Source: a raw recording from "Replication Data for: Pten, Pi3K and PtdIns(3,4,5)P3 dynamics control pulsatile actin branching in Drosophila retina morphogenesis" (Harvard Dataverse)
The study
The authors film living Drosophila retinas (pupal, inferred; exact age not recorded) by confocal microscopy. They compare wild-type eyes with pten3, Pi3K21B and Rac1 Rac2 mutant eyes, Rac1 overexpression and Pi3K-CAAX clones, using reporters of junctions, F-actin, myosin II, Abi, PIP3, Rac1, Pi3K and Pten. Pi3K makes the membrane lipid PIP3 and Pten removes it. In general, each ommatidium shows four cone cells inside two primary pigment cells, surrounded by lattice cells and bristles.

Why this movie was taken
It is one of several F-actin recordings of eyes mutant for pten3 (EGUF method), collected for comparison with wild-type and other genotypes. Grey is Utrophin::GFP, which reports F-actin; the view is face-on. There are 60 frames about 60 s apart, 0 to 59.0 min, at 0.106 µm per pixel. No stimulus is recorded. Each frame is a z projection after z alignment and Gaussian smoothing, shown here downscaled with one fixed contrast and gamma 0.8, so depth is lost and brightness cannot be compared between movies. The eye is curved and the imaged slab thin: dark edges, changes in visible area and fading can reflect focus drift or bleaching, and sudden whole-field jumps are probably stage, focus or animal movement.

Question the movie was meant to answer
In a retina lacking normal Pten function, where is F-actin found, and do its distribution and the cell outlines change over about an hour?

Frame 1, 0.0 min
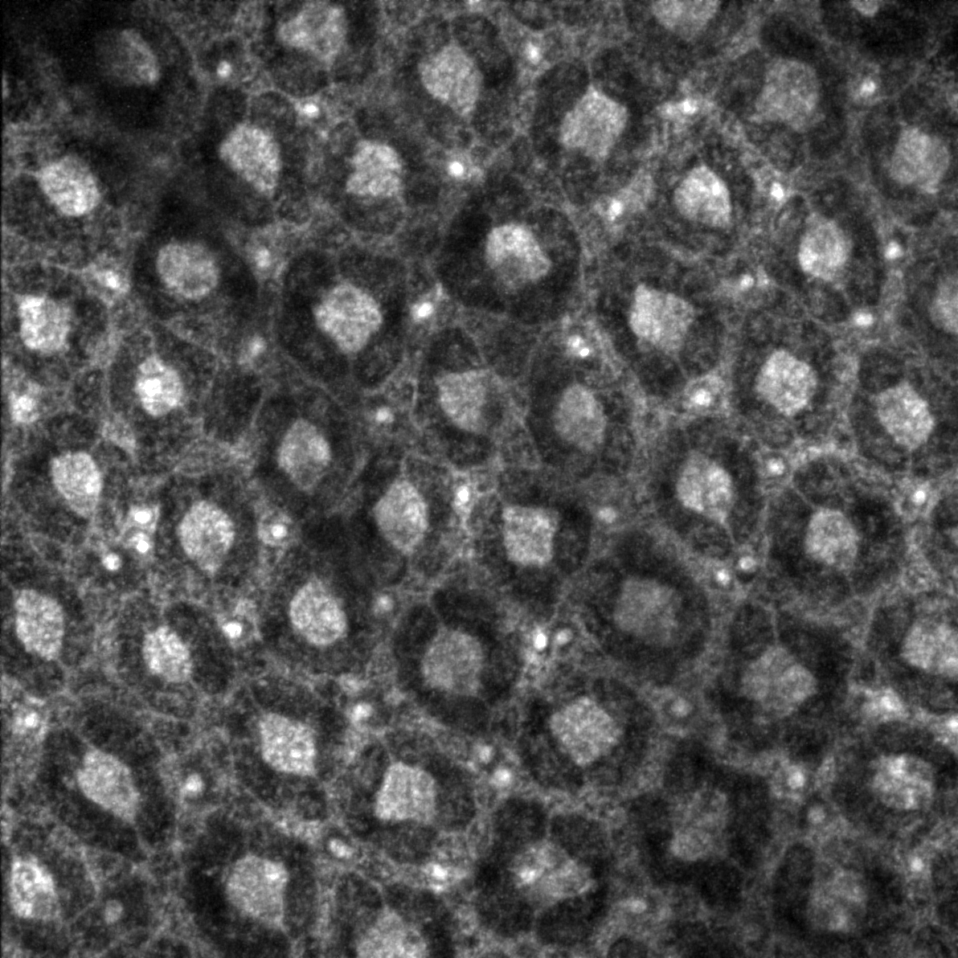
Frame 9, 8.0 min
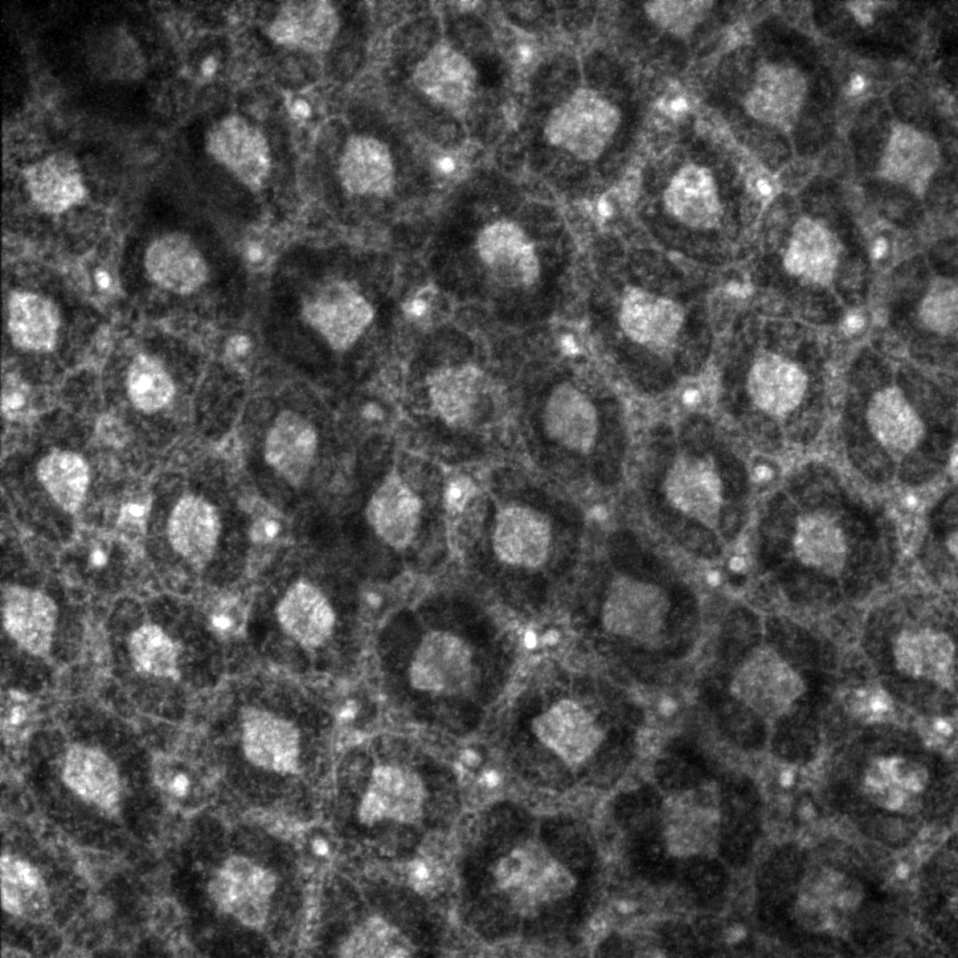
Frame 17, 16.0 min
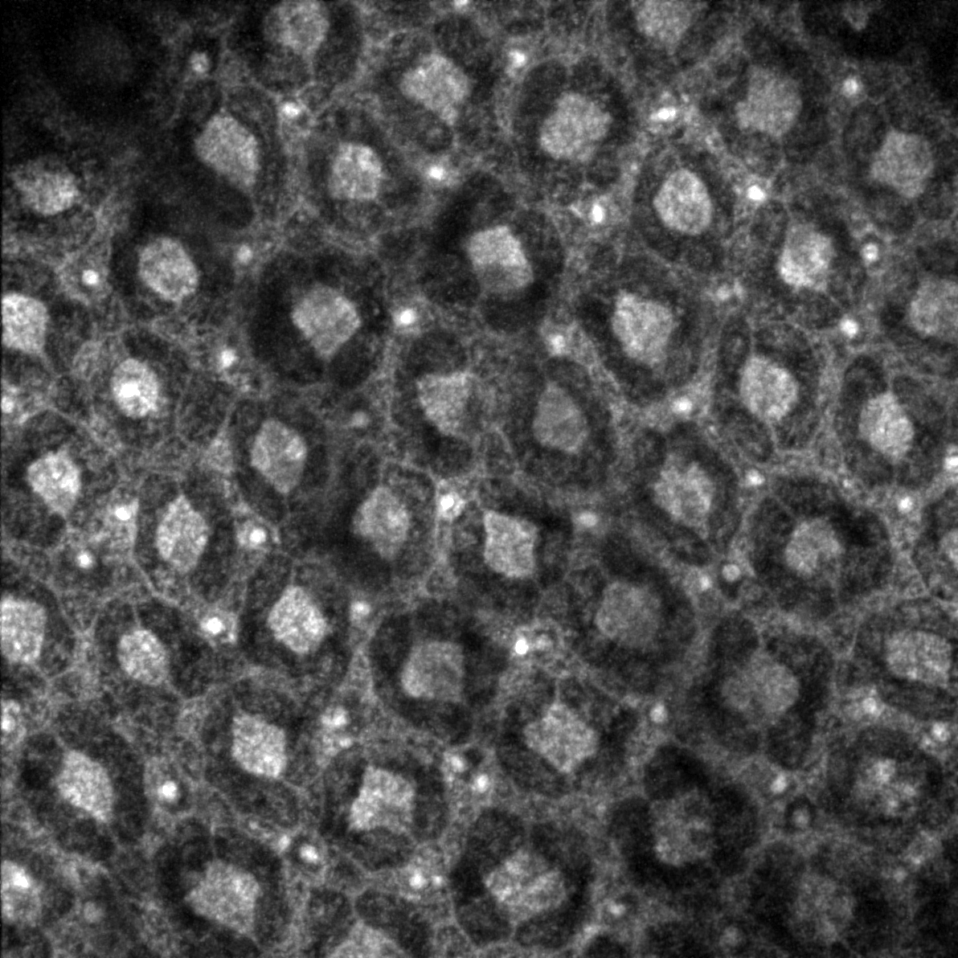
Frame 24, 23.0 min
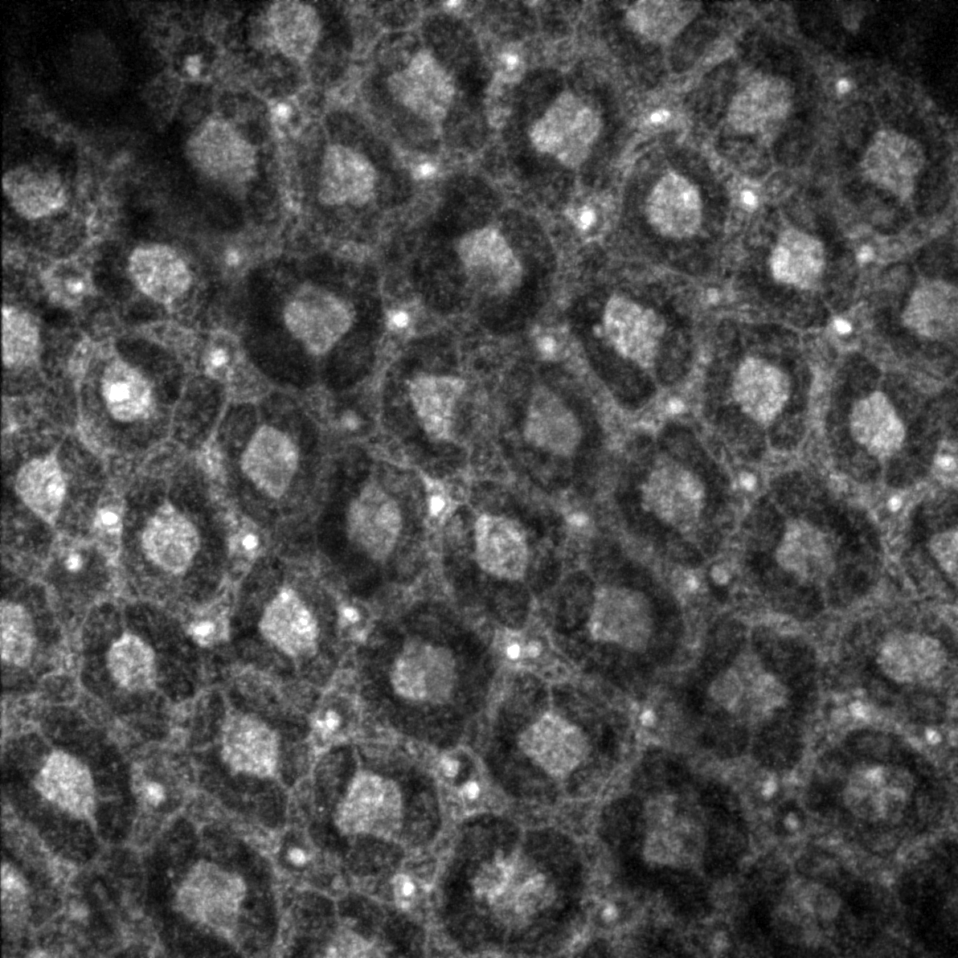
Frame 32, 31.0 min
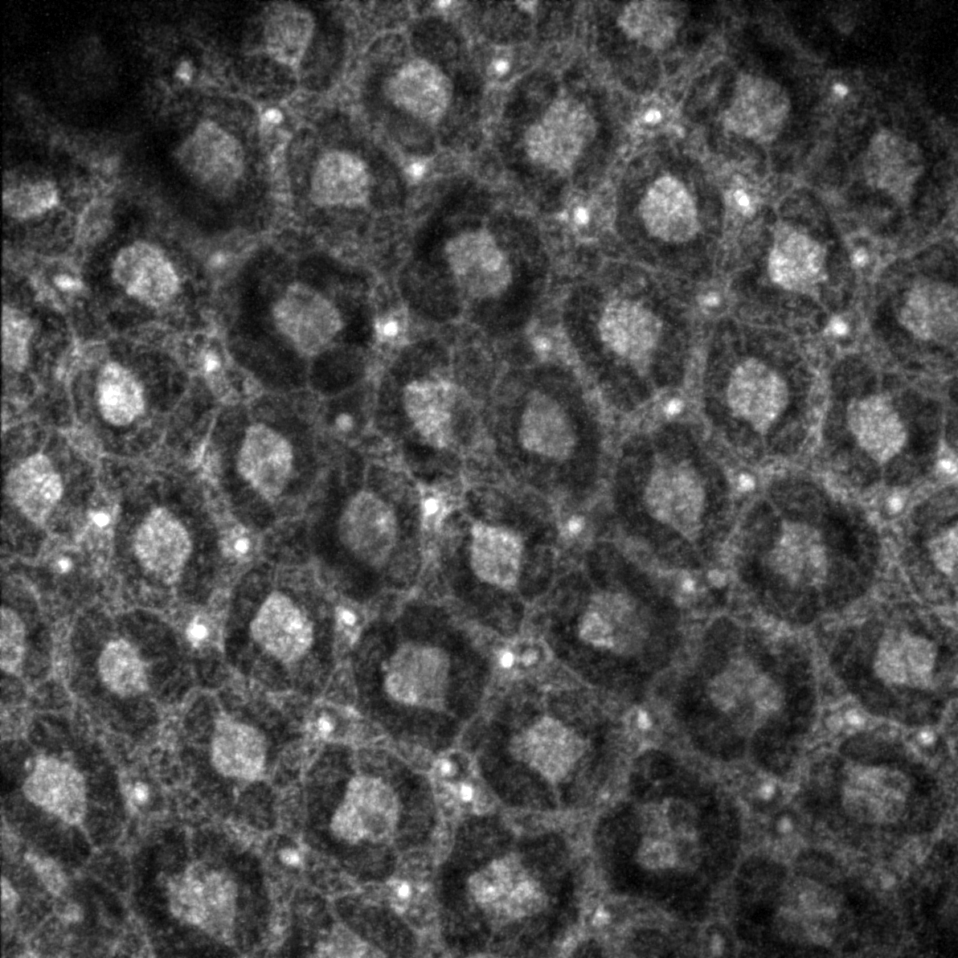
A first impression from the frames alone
Cone-cell actin caps widen by about 13% while ommatidial spacing stays almost fixed. In the earlier measurements, median cap area rose from about 31 to 35–36 µm² while group spacing grew only 1–2%, so the caps gained area inside units of nearly constant size. The primary pigment or lattice cells would then have to give up apical area. A wild-type movie measured the same way did not widen. Inference: cone cells may expand their apical faces under raised PIP3, or the eye may be at a different developmental stage. Slow depth drift or a changing threshold as signal fades could also give the trend.

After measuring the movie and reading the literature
Lens-cell actin caps grow about 10% hourly
In one film of a Pten-mutant fly eye, 29 of 35 measured actin caps over the lens-making cone cells grew in an hour, by a median of about 10%; the cause is untested, and cone cells are already reported to grow in normal development.

What is missing comes first. No junction marker, recorded age, z-stack or set of age-matched wild-type eyes was available, so the cause of this change was not tested, and the bright actin cap stands in for the cone-cell surface.

What is seen is solid for this one movie. Of 35 caps followed from start to end, 29 grew, with a median gain of 10.3%; other settings and a threshold-free edge gave 8-10.5%, and a mean profile gave 15%. The rise is steady, 11.2% per hour with an interval of 8.2-14.2. Spacing rose 0.8%.

Fading does not make it: artificial dimming, noise and lower contrast moved measured area by under 1%, blur lowered it slightly, and a true enlargement was recovered. Caps that dimmed least and most grew alike, every quadrant grew, and edges stayed sharp. Each frame is a smoothed z projection, however, so a slab sliding uniformly through flared caps could still produce it. The other movies are excerpts, of which four are labelled as such, and their place in development is unknown.

The interpretation is not supported. Other cells would not have to give up area: a 1.7% larger unit supplies about 3.2 um2, and the caps gained about 2.8 (arithmetic). The dark primary ring moved outward, not inward, although brightness weakens that measure. By eye the lattice narrows.

Nor is a Pten effect shown. pten3 movie 5 repeats the rise, but pten3 movie 10 is weak, and Rac1 Rac2 also rises. The wild-type evidence is mixed: movie 4 rises by slope, 6.1% per hour, but is significant in only one of four matched-cap settings and flat in the mean profile, while movie 1 falls. Movie 1 has lumpy caps, yet its ten most homogeneous caps also fell. These results count against growth in every eye as well as leaving genotype open. The Rac1 Rac2 rise is uneven across the field and larger in dimming caps, so it may be partly optical.

Normal maturation remains the simplest account, at about 60%, mainly because live junction imaging already reports that fly cone cells increase apical area over about ten hours (PMC8180261). Faster growth under raised PIP3 is at about 15%, with a distant precedent in colon cells (PMC5974425). What is left as new is only a one-hour rate for actin caps in pten3 eyes of unknown age. The source paper was not found, and its record does not mention cone area.

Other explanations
1. Raised PIP3 speeds cone apical expansion (about 15%). For: the two largest rises are pten3 (main, movie 5), and PTEN loss enlarges the brush border in a human colon line (PMC5974425). Against: pten3 movie 10 is no faster than wild-type movie 4 or Rac1 Rac2; ages unmatched; three against two movies.
2. Slow z drift or tilt through domed or flared caps, recorded only as projections (about 15%). For: dark corners spread; Rac1 Rac2 gains follow position and dimming. Against, main movie: constant edge width, all quadrants rise, least- and most-dimmed caps gain alike (0.090, 0.098). Uniform drift is not excluded.
3. Fading or threshold artefact (about 3%). Against: simulated fading gives 0-0.7% and the threshold-free edge agrees.
4. Actin spreading under an unchanged outline (about 7%). Not testable without a junction marker; cap edges look polygonal throughout (by eye).

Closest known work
Nearest: PMC8180261 (opened, passages): live Ecad::GFP retinas; cone cells increase apical area as they intercalate (text; Fig. 1E caption, 4 ommatidia). Same: cone apical growth in the pupal retina. Differs: not pten3, junction marker, hours-long; figure values not visible to me. Left as new: only a one-hour rate for actin caps in pten3 eyes of unknown age.
PMC5974425 (opened, passages): PTEN knockout enlarges the brush border in Ls174T:W4 colon cells. Same: PTEN limits apical size. Differs: human cell line, not growth over time, no fly eye.
PMC12848579 (not opened; abstract): F-actin changes as pupal pigment cells mature; relevant to stage only.

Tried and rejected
First segmentation used a reference ring overlapping the caps; replaced. A second mixed bristle and lattice spots with caps and lost tracks at the field jump in pten3 movie 10 near frame 41; replaced by wider shift search and stricter selection.
Wild-type movie 1 is a poor control because its caps hold bright lumps inside a fainter outline (by eye), but its 10 homogeneous caps also fell (-7.6%/h), so this fall counts against general growth.
Area budget: a hexagonal unit at 14.85 um is about 191 um2, so +1.7% is about 3.2 um2, similar to the cap gain of about 2.8 um2 (arithmetic; no interval on spacing). The dark primary ring's outer half-radius moved out, 6.47 to 6.68 um, but surrounding brightness rose too. No cell class was segmented, so who gains or loses area is untested.

